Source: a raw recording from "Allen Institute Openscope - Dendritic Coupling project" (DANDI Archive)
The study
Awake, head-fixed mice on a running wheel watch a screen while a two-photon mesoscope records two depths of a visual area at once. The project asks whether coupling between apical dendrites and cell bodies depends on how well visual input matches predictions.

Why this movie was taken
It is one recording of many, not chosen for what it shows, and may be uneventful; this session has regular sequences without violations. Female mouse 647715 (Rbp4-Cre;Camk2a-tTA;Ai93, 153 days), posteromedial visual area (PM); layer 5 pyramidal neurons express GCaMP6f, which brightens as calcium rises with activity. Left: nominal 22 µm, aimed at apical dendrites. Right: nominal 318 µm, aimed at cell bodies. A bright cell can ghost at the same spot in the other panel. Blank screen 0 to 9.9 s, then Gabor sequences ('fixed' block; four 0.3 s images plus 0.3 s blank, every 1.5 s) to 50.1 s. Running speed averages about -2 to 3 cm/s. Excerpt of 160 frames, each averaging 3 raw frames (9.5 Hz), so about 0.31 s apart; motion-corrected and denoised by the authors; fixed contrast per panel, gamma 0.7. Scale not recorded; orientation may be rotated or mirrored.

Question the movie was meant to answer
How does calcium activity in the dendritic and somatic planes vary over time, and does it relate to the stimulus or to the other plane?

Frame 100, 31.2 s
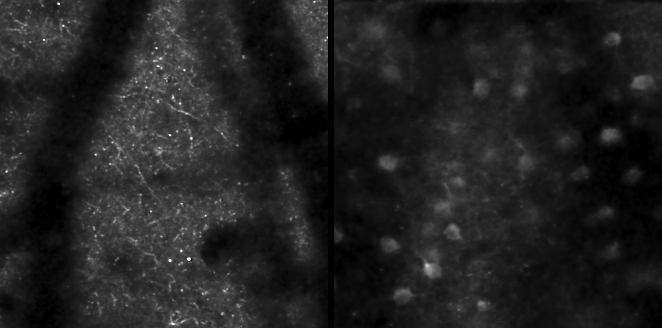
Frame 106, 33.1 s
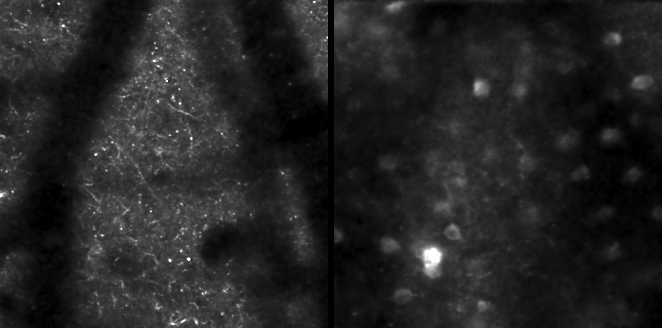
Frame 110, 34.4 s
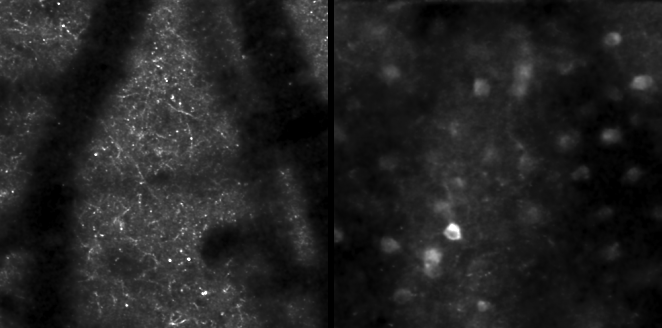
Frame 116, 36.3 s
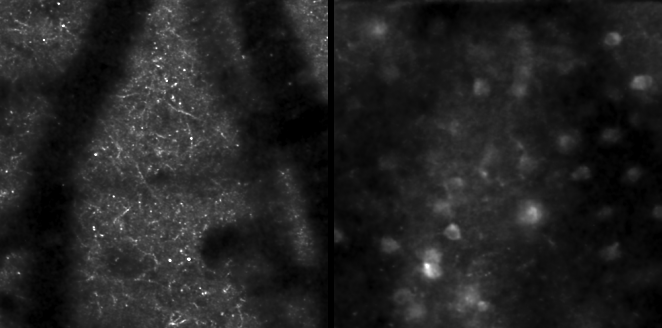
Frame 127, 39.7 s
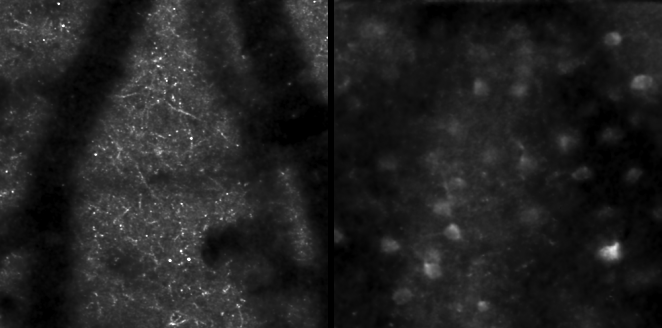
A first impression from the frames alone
One tuft branch flashes repeatedly, each time starting about 0.5 s into a sequence. Seen: the same branch brightens at 28.4, 41.9 and 47.9 s, with no soma at the matching deep position. With sequences every 1.5 s from 9.9 s, all three starts fall at about 0.5 s, during the second Gabor. The notes treated the flashes separately. Inference: this dendrite may receive occasional input tied to one sequence element, even though its somatic neighbours show no reliable locking. Three events landing in one frame-sized phase bin is only mildly unlikely (about 1 in 20 for a branch chosen in advance), and many branches could have been picked. The branch also skips most sequences and looks somewhat raised at other phases, such as 47.0 s.

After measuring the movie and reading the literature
Dendrite flash timing rests on mixed events
A thin nerve-cell branch in mouse visual cortex lit up three times at about the same moment of a repeating picture sequence, but only two of the three flashes have the same shape, so the shared timing does not show that this branch follows one of the pictures.

The test this claim needs first, blind event detection over the whole 37,456-frame session, could not be run: only a 50 s excerpt was available, and it holds 3 branch events in about 27 sequences.

Those three brightenings are there. They begin at 28.4, 41.9 and 47.9 s, far above the branch's baseline (z 13-26), with no image shift and a flat surround. They look like real calcium transients.

They are not three of a kind. In 2 of 3, the shaft lights as one line together with a distal piece lying in line with it, and the midlines agree within 0.2 px over most of the shaft. In the second event only two compact spots light near the upper end, the distal piece stays dark, and the midline departs by 1 px and at the end by 3-4 px. I infer another fine process or spines touching the branch; a local event in the branch remains possible, since the spots overlap pixels lit in event 3. Francioni and colleagues describe tuft-wide events, rare local ones, and spines mistaken for local dendrite signals.

The shared timing is weak evidence. Displayed frames average 0.315 s, so the rise lies between 0.47 and 0.84 s, across images two and three. At that resolution two events agree by chance 41% of the time and three 13%. A 0.1 s window makes the branch look unusual (p 0.02-0.03), but it is finer than the frames and was met after the finding was seen. A first residual test also favoured locking (p 0.003 in the distal piece); a robust version did not.

One result complicates my earlier view. A sensitive detector finds 95 other tuft onsets leaning to a mean phase of 0.53 s, the branch's own phase (p 0.004 treating onsets as independent, 0.012 with per-sequence jitter, 0.059 keeping co-active frames). A stricter detector saw no lean. So weak stimulus modulation of the whole plane is plausible; it makes agreement easier (49% for two, 21% for three) and makes this branch less special. The branch-specific claim does not follow.

In 3 other Gabor movies, 0 of 52 tuft patches repeat the pattern. No soma beneath the branch means little, as tufts can lie beside their cell bodies. Two displaced deep cells rise with both whole-branch events but also fire alone: leads, not parents.

Best reading: ordinary sparse tuft activity, with coincidence and perhaps a plane-wide lean, about 80%. No paper on this dandiset was found.

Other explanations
1. Unreliable input to this branch tied to one sequence element (about 12%). For: the 0.1 s results and the residual test of a check. Against: one dissimilar event, frame-resolution chance, and the same phase preference across other tuft onsets. Needs the full session, not available here.
2. Source of event 2: another fine process, spines or boutons touching the branch (about 70%) versus a local event within it (about 30%); these are judgements, not calculated. For a separate source: midline departs by 1 px and, at the upper end, 3-4 px, and the two spots sit on opposite sides of the traced axis. Against: both spots overlap pixels that light in event 3, and in event 3 the first spot is itself +0.82 px off my hand-traced axis.
3. Whole-cell events with a laterally displaced soma. Cells near (305,278) and (68,294) rise with events 1 and 3 but also fire without the branch, e.g. frame 129. Best soma-plane correlation 0.65 exceeded all 145 circular shifts (95% 0.58), but rests on two shared events. A lead only.
4. Motion or focus: no sign of it. Crosstalk beneath the branch: none. A tuft blob at (248,168) in event 2 matches a deep cell at (248,173) and looks like crosstalk, as may the tuft patch near (94,262), above very active deep cells.

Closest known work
Nearest: PMC6974354 (Francioni 2019; passages opened). V1 layer 5 tuft transients are mostly tuft-wide; under 3% are branch-specific and mostly small; about 40% of somatic events attenuate towards the tuft; visual stimulation does not change this; spines can mimic local dendritic signals in small ROIs. Same: layer 5 tuft, awake mouse visual cortex, multi-segment events and one apparent local event. Differs: identified neurons in V1; here area PM, dense label, unknown parent cell, Gabor sequences. Nothing firm is left as new.
PMC10860604 (Gillon 2024; passages opened): A-B-C-D-G Gabor sequences, distal apical dendrites versus somata in V1, averaged over ROIs; no single-branch timing in the passages read.
PMC10849505 (passages opened): sequence-locked temporal structure in layer 2/3 V1 somata. Differs in layer, area and compartment.
PMC10192216: not opened; earlier dataset of somata and apical dendrites.

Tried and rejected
Motion. Crosstalk under the branch. Residual locking outside the events: apparent in a check, absent with median baseline and clipping in a check. Soma plane of this clip: 82 detected events p 0.03 independent, 0.11 framewise; 7 patches aligned within 0.1 s against 1.1 expected, but patches repeat cells, and at ROI level it is 1 of 27, p 0.14-0.19. Detector check: the same method gave framewise p 0.022 in the tuft plane of the AM session of this animal and 0.0005 in one other mouse's soma plane, so it can find locking. Not run: whole-session blind test, violation blocks, event times at the 9.5 Hz raw rate; these need data outside the excerpt. The display averages 3 frames of denoised video, which limits timing and may hide small events, but would not by itself create localized bright events.

